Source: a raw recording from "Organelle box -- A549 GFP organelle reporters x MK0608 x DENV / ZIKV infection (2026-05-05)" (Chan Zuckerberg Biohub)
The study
Live human lung adenocarcinoma A549 cells carrying one GFP organelle marker and one mCherry virus reporter are imaged in 3D every 6 h on a spinning-disk confocal. With this marker, the conditions are uninfected with DMSO (vehicle), uninfected with the antiviral MK-0608 (30 µM), and Zika virus with DMSO.

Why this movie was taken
It is one of 16 fields of well G2, uninfected with DMSO, a control for the drug and virus wells. Top left, GFP-G3BP1 (stress-granule marker); top right, label-free phase, one plane; bottom left, mCherry pAL17, a ZIKV translocation sensor; bottom right, merge (GFP green, mCherry magenta). From general knowledge, such sensors are anchored in the endoplasmic reticulum and move to the nucleus once cut by the viral protease. Four frames, at 0, 6, 12 and 18 h after the first; 0.353 µm per pixel. GFP is a maximum projection that may miss part of the cells' depth. Fluorescence is reduced in size, at gamma 0.7 and fixed contrast; the brightest parts can saturate. Bleaching, drift and focus are uncorrected; cells can move, divide or detach unseen between frames. The field was not chosen for any event.

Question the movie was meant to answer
Without virus or drug, how do the G3BP1 and sensor signals and the cells look over 18 h, and does anything change?

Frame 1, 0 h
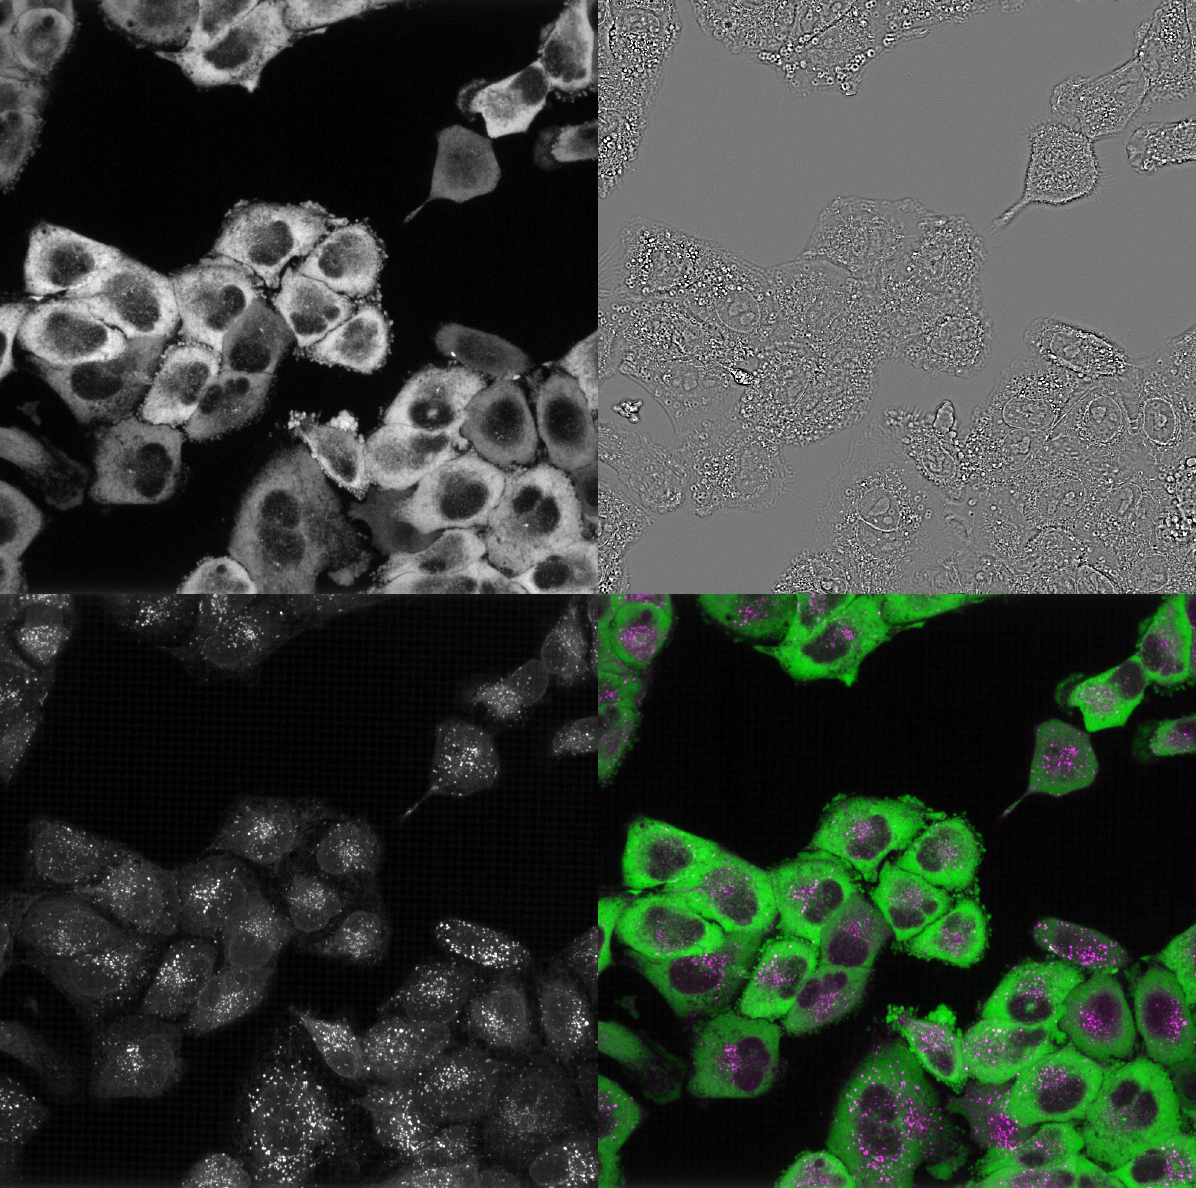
These A549 lung epithelial cells are in a resting, translating state, with G3BP1 dispersed through the cytoplasm. G3BP1 is an RNA-binding protein; in stressed cells, when translation initiation stalls, it condenses with untranslated mRNA into stress granules. Here GFP-G3BP1 fills the cytoplasm smoothly and is largely kept out of the nuclei. The few small bright specks are too sparse to suggest a granule response. Neighbouring cells differ in brightness, probably because they express different amounts of the marker.

The sensor should stay tethered to the ER until viral protease frees its mCherry to enter the nucleus. It gives a faint cytoplasmic haze plus bright puncta, many clustered beside the nucleus. These may be lysosomes holding acid-resistant mCherry, or sensor aggregates. Some nuclei carry a weak signal but none stands out as strongly filled, so this is the uncut baseline.

The cells form cohesive islands that cover only about half the field, and phase shows intact nuclei with nucleoli and vesicle-rich cytoplasm. At the tip of a small chain, one weakly expressing cell touches its neighbour only at a corner; it is drawn up and trails a thin process, probably a retraction tail. A large cell has two nuclear lobes or nuclei. A shrunken, blebbed cell may be stressed or dying, though its nucleus still has a clear outline. Without virus or drug, the next 18 h test whether growth, crowding or imaging alone alters either reporter.

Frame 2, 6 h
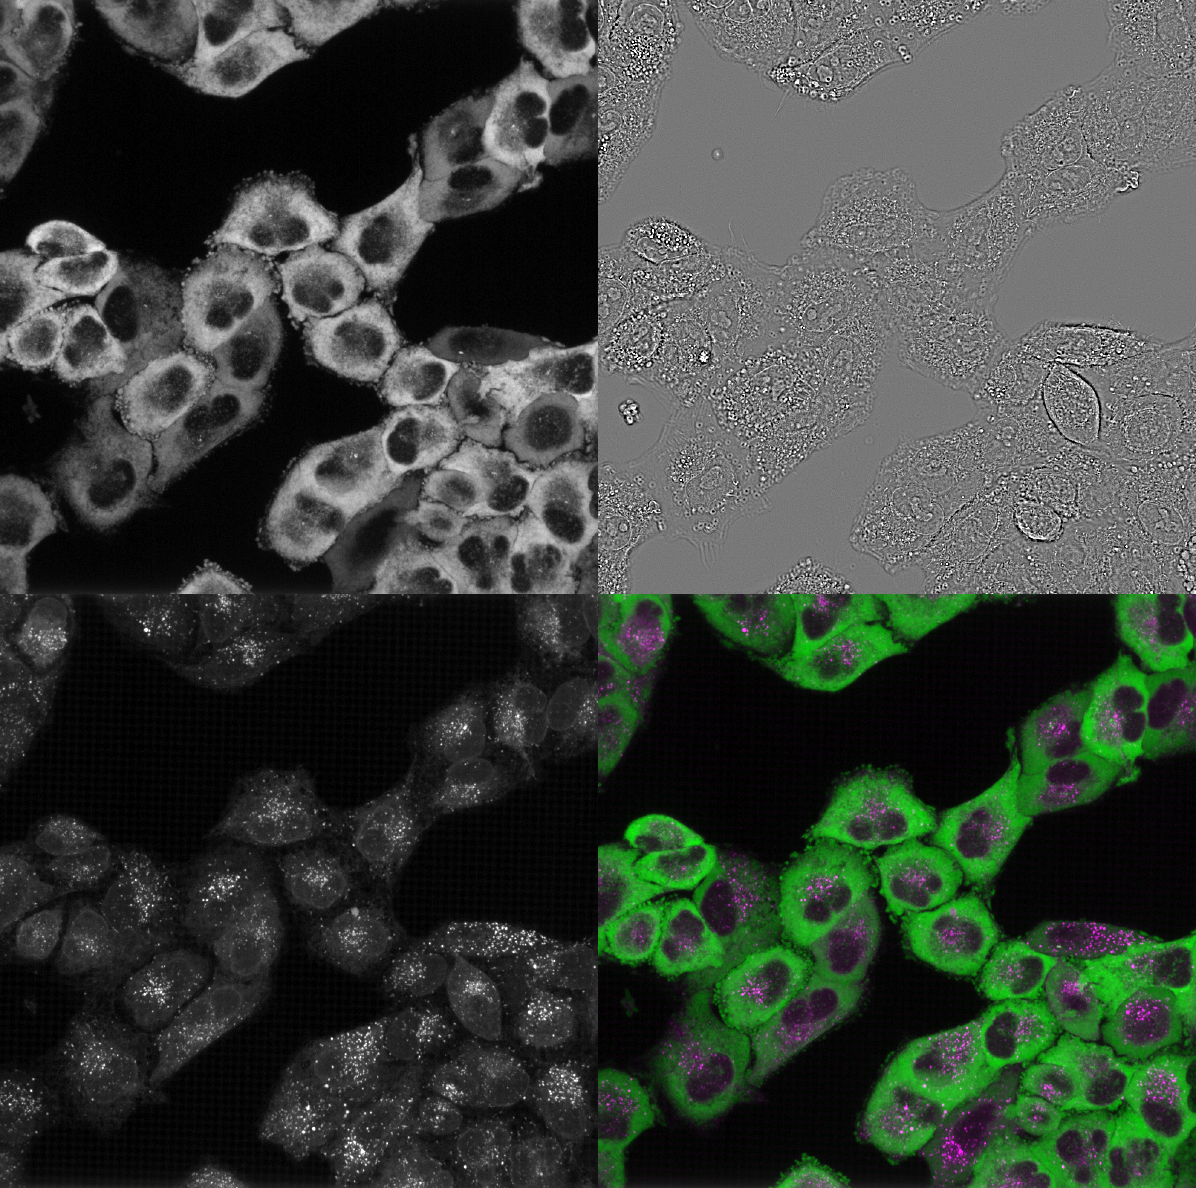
The A549 cells have rearranged by crawling and spreading while keeping their contacts. The central island now reaches both neighbouring islands through narrow chains of cells, closing gaps that were open at 0 h. Where the tailed cell stood, two flat, adjoining cells of similarly weak G3BP1 now lie side by side. They could be its daughters, since that cell was already drawn up at 0 h, but it may simply have spread beside another weak expresser. Small, closely paired cells at the left island's edge and in the crowded lower-right island could also be recent daughters. In the lower-right island one weakly expressing cell is drawn into a thick lens and a small neighbour is rounded, yet neither shows condensed chromosomes, so no mitosis was caught.

G3BP1 remains smoothly cytoplasmic, with only sparse specks, so migration and crowding have not triggered a visible stress-granule response. The sensor likewise keeps its haze and juxtanuclear puncta without nuclear filling, as expected without viral protease. Many puncta sit beside indented nuclei, which fits lysosomes gathered near the centrosome but does not exclude aggregates.

The blebbed cell and the large two-lobed cell can no longer be identified; they may have moved, changed shape or detached, so the blebbed cell's death is unconfirmed.

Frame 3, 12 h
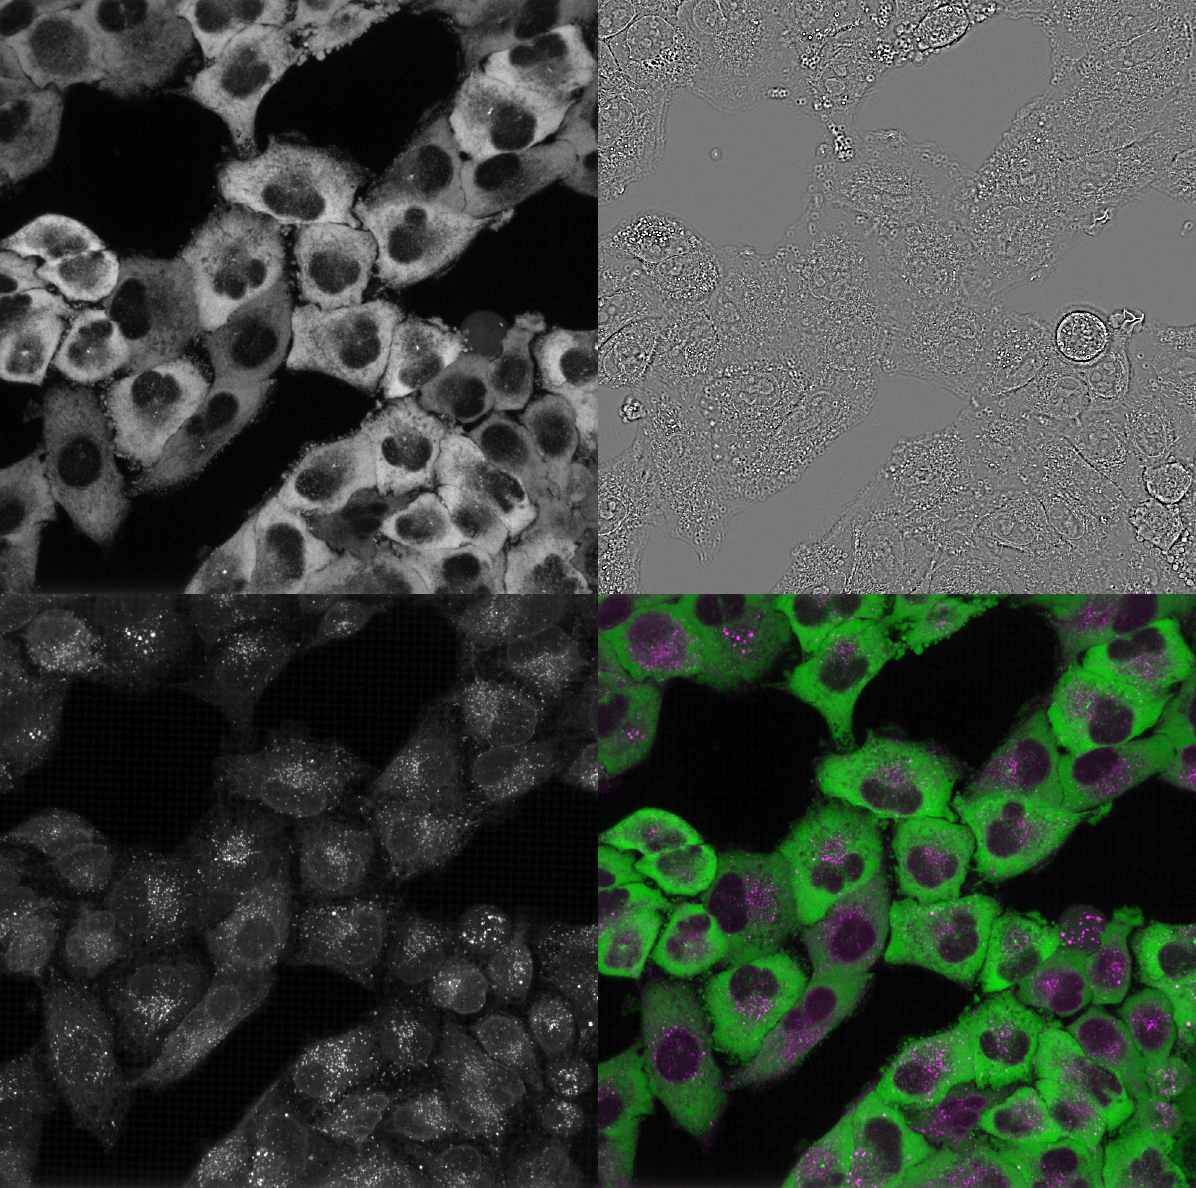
The A549 cells keep spreading and joining islands, and now cover about 70% of the field. A tapered cell from the upper island now reaches the central one, and central cells are broader and pressed into straighter borders, probably as lamellipodia advance and neighbours build adhesions.

In the lower-right island, a weakly expressing cell has rounded into a sphere about 18 µm across. Its G3BP1 is even, with no dark nucleus, and sensor puncta lie around its periphery. This suits mitosis, when nuclear envelope breakdown lets cytoplasmic proteins mix, but no chromosomes are visible, so a dying or detaching cell remains possible. It is very probably the spindle-shaped, puncta-rich cell at that island's edge at 0 and 6 h: the place, the weak G3BP1, the coarse puncta and one bright G3BP1 speck all match. Beside it lie four cells with roughly three times its G3BP1, where two moderately expressing cells lay at 6 h; these could be two daughter pairs, though no division was caught. Deeper in the island, two small touching cells are also rounded, either recent daughters or cells drawing up.

G3BP1 stays smooth with sparse specks, arguing against widespread stress-granule assembly. The sensor outlines some nuclei, consistent with ER and nuclear-envelope tethering, without strong nuclear filling. Its brightest puncta have dimmed while the haze holds steady, so uniform bleaching is not enough; bleaching, turnover or dilution of long-lived puncta against a renewed haze could explain it.

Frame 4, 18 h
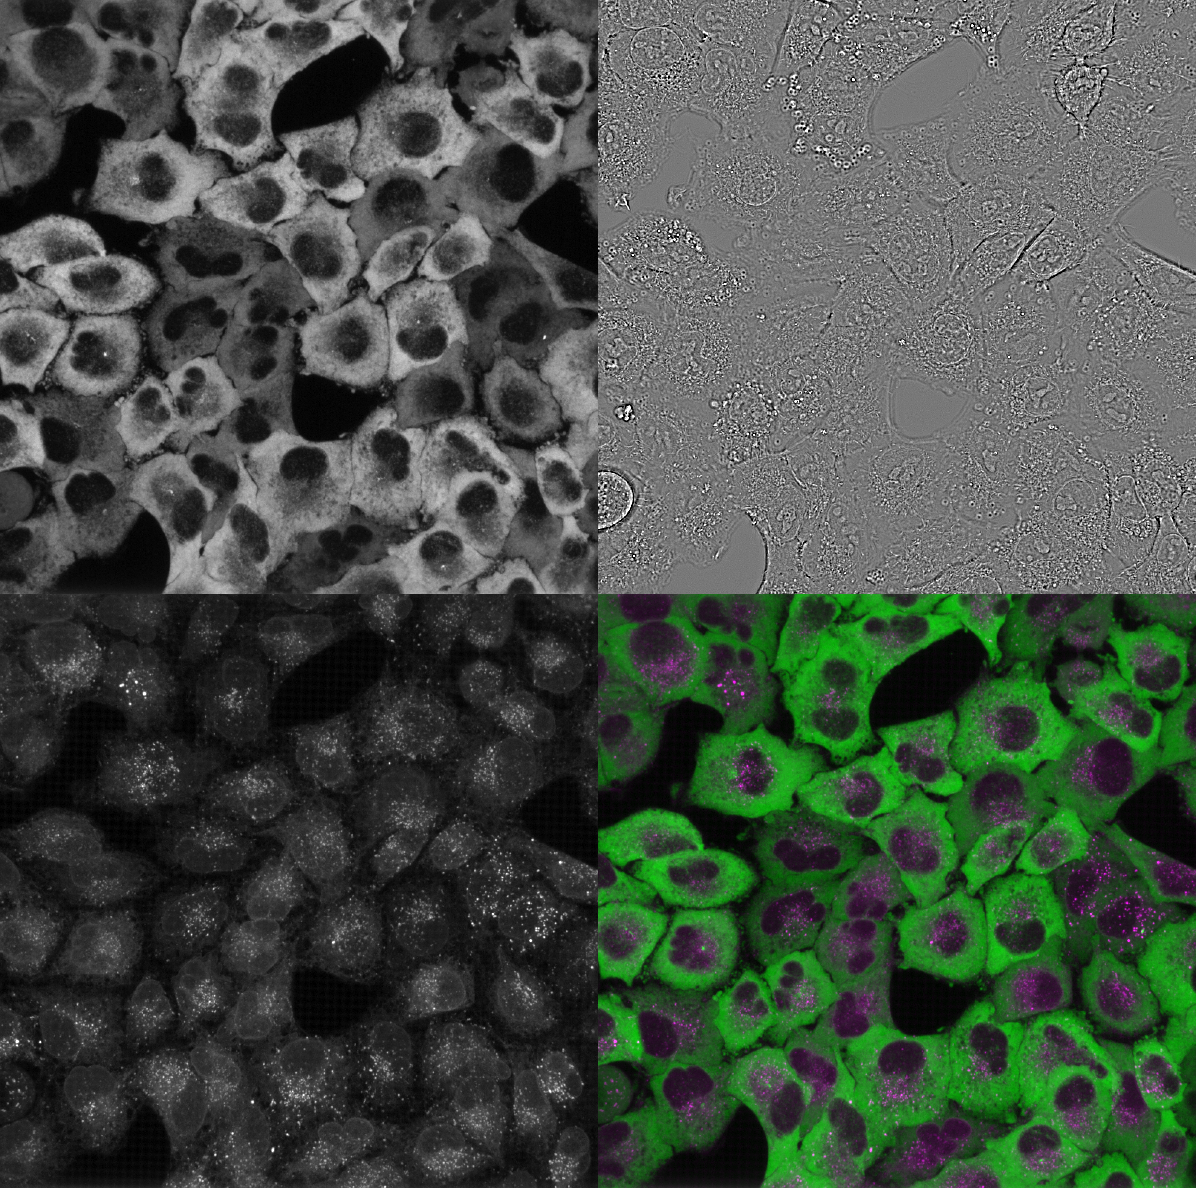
The A549 cells are dividing as their islands merge into a nearly continuous sheet. Near the field's upper edge, two weakly expressing cells, their centres about 18 µm apart, are still joined by a thin neck. Each has a narrow, G3BP1-poor bar lying across the axis between them, probably separated chromosomes, and fine retraction fibres still tie the pair to the substrate. This fits telophase with cytokinesis nearly complete.

The cell rounded at 12 h is gone; near its former place lie two nuclei in flat, weakly expressing cytoplasm with the same coarse sensor puncta and a single bright G3BP1 speck. It very probably went through mitosis and spread again, although whether it made two daughters or one binucleate cell is unclear. Two small, elongated neighbours nearby may be another daughter pair, and a newly rounded cell at the field's left edge has even G3BP1 without a dark nucleus, again suggesting mitosis.

The cells now cover more than 80% of the field, from about half at 0 h, and have risen from roughly 45 to 70, so space per cell has hardly changed. Added cells, from division and probably from outside, therefore account for most of the filling, with migration and spreading distributing them. Concave gap margins suggest cells pulling on one another across adhesions.

G3BP1 remains diffuse, with only isolated specks, often one beside a nucleus, so crowding has not produced a visible stress-granule response. The sensor keeps its juxtanuclear puncta and faint nuclear outlines without strong nuclear filling.

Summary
Uninfected A549 cells carry two reporters that should stay quiet without stress or viral protease. G3BP1 disperses in translating cytoplasm and, from other work, condenses with stalled mRNA into stress granules. The sensor should remain at the ER unless protease releases its mCherry to the nucleus.

At 0 h, separate islands show smooth cytoplasmic G3BP1 and sensor haze with juxtanuclear puncta. By 6 h, narrow chains of cells link islands. By 12 h, cells are broader, another bridge has formed, and one weakly expressing cell, recognisable since 0 h, has rounded with even G3BP1 and peripheral puncta. By 18 h, a nearly continuous sheet leaves a few gaps, and two nuclei lie in similar cytoplasm where that cell was. A separate pair, still joined by a thin neck with a G3BP1-poor bar in each half, shows a division nearly finished, and another rounded cell appears at the left. Cell cover rises from about half to more than 80% of the field while cells rise from roughly 45 to 70, so added cells explain most of the filling. Division could supply much of this: A549 cells elsewhere divide about every 21 h (PMC4964947). Cells entering from outside the field probably add to it. Neither reporter visibly changed compartment.

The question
The movie answers this partly. All four frames show mainly diffuse cytoplasmic G3BP1 with sparse specks, and a sensor with haze, puncta and faint nuclear outlines but no strong nuclear filling. Two Zika-infected fields from this experiment do develop strongly filled nuclei, and one also shows many bright G3BP1 granules, so such changes would have been visible here. Cell number and arrangement change most, from islands at 0 h, through bridges at 6 and 12 h, to near confluence at 18 h. Most cells look intact, but the fate of the blebbed cell at 0 h is unknown. The brightest sensor puncta lose about half their intensity by 18 h while the haze stays level; two other uninfected fields of the well show smaller falls. Bleaching, turnover or dilution of old puncta could explain this. Six-hour gaps could hide transient granules, divisions and deaths. One field cannot establish the control's variability or measure its difference from drug or virus wells.

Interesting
1. Many cells have lobed, paired or fragmented-looking nuclei, including several at 18 h. This could reflect failed cytokinesis, missegregation or nuclear deformation. I am confident of the shapes as G3BP1-poor areas, but not of the cause; some may be overlapping nuclei. A DNA and lamin label with imaging every few minutes, compared with parental A549, would test it.

2. One weakly expressing cell can be followed by its coarse sensor puncta and a single bright G3BP1 speck: spindle-shaped at 0 and 6 h, rounded at 12 h, two nuclei in flat cytoplasm at 18 h. This is probably one lineage passing through mitosis, and its puncta and speck apparently persist. My confidence is fairly high for identity, lower for whether it made two cells. The large two-lobed cell at 0 h also has coarse puncta but is a separate cell. Frequent imaging with DNA and LAMP1 labels would help.

3. Some cells carry a single G3BP1 speck beside the nucleus, clearest at 12 and 18 h. It could be a small condensate, a marker aggregate or material near the centrosome. The specks are clear, their identity is not. Pericentrin and poly(A) RNA staining, cycloheximide and endogenous G3BP1 staining could distinguish these.

